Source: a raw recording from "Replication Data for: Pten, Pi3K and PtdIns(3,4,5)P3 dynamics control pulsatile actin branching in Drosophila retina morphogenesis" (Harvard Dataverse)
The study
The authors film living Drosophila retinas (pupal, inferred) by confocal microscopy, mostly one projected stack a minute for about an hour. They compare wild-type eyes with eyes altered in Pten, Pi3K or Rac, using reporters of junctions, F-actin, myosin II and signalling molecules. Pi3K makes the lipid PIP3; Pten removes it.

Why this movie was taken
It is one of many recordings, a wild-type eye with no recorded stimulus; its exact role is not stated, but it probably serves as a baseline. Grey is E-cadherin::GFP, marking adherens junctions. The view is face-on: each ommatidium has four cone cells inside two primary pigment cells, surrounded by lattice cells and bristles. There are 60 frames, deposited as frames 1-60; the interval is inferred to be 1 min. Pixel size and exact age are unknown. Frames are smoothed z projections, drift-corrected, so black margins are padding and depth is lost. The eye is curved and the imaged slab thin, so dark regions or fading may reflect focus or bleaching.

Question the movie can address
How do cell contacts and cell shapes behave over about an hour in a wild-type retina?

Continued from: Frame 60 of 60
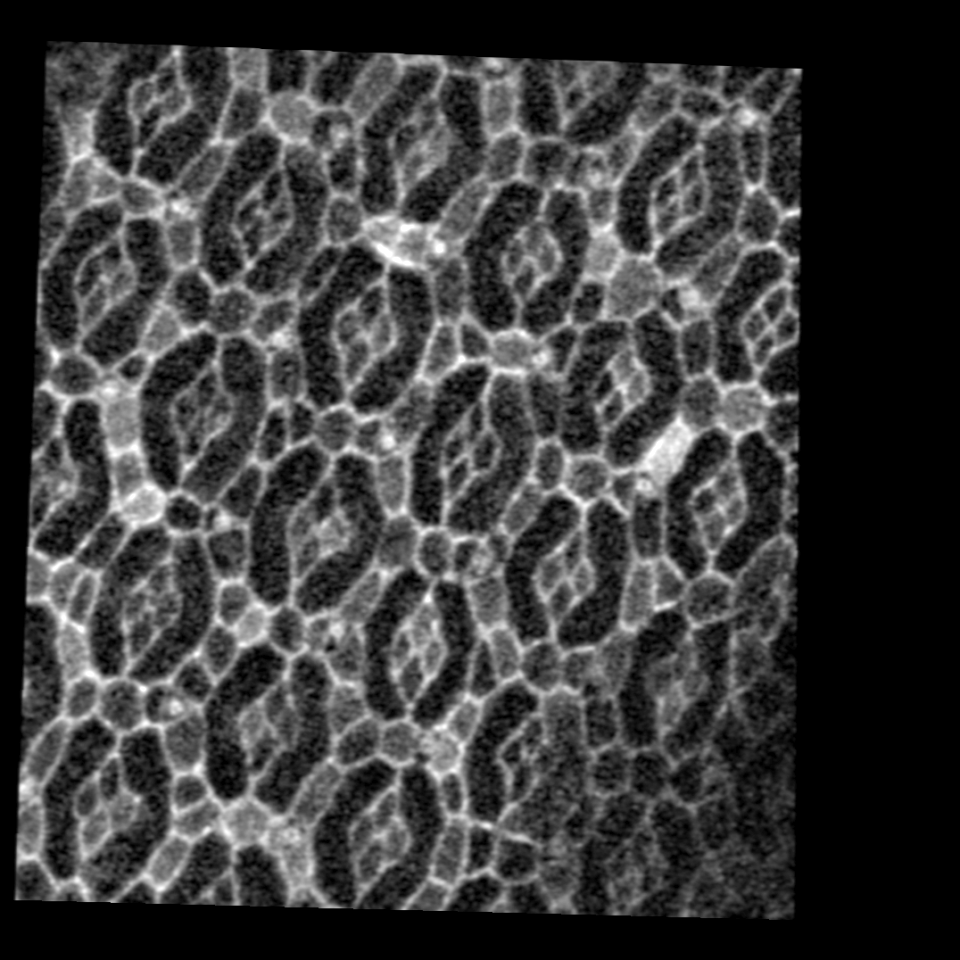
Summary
In this pupal eye epithelium, E-cadherin junctions bind neighbouring cells and, through catenins, couple their actomyosin. This lets contacts change length while adhesion holds. At the start, primary pigment cells already enclosed nearly every cone-cell quartet, but the lattice still held side-by-side cells. At 1–2 min (frames 2–3), dense E-cadherin clusters, probably photoreceptor junctions, flashed into view beneath the cone cells, a focal shift and not assembly.

Lattice contacts lengthened and shortened through the hour, and two rows rewired. In one, a dark cell lost its contact with the cell above by about 21 min (frame 22) and a pale cell then spanned the row; this reversed at about 57 min (frame 58). In the other, a side-by-side pair turned into single file between about 24 and 42 min (frames 25–43) and stayed so. A faded corner returned intact within one frame at about 40 min (frame 41), showing its junctions had not dissolved. The resolvable primary pigment rings persisted, and I followed no cell loss.

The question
The movie answers this well for the focused part of the eye. Lattice contacts fluctuate: in 55 that could be measured cleanly, length varied by about a third of its mean, well above the measuring noise, and 53 reversed direction at least once. Little of this variation was shared between contacts, so a uniform focal shift cannot explain most of it. Most swings keep neighbours, but the two rows show that contacts can also close and be replaced, lastingly or for only about 35 min. In both, lattice–primary contacts grew where lattice–lattice contacts were lost, as expected from the preferential adhesion described for this tissue (PMC8180261). Primary pigment rings stay closed, and most cone-cell quartets stay near a four-way meeting.

The movie does not establish a regular rhythm, nor that actomyosin drives the changes, because myosin is unlabelled. Local depth changes may still contribute, and the fading corner means other exchanges or losses could have been missed. A myosin reporter imaged with the junctions in full z stacks would help.

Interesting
1. One lattice cell beside a bristle group keeps an unusually strong interior signal for the hour. Its width hardly changes, and its brief dimming before frame 41 ended with the refocus. I am sure of the signal, unsure of the cause. Full z stacks with a membrane marker, a caspase reporter and longer filming would separate height, internal E-cadherin and elimination.

2. The dark cell displaced in the reversible exchange loses almost half its apical area yet is still present at the end. It is a better candidate for later removal than the bright cell, but this is a guess. A caspase reporter and longer filming would test it.

3. In one ommatidium, the polar and equatorial cone cells go from meeting almost at a point to sharing a short contact from about frame 24 onward. This fits the slow, roughly ten-hour cone-cell exchange known from other work (PMC8180261). I am moderately sure, because the contact is close to the resolution limit. Higher resolution over several hours would test it.

4. In one ommatidium, one primary pigment cell is paler inside than its partner from the first minutes to frame 60. The partners may differ in height or cytoplasmic reporter. An independent cytosolic marker with 3D imaging would test it.

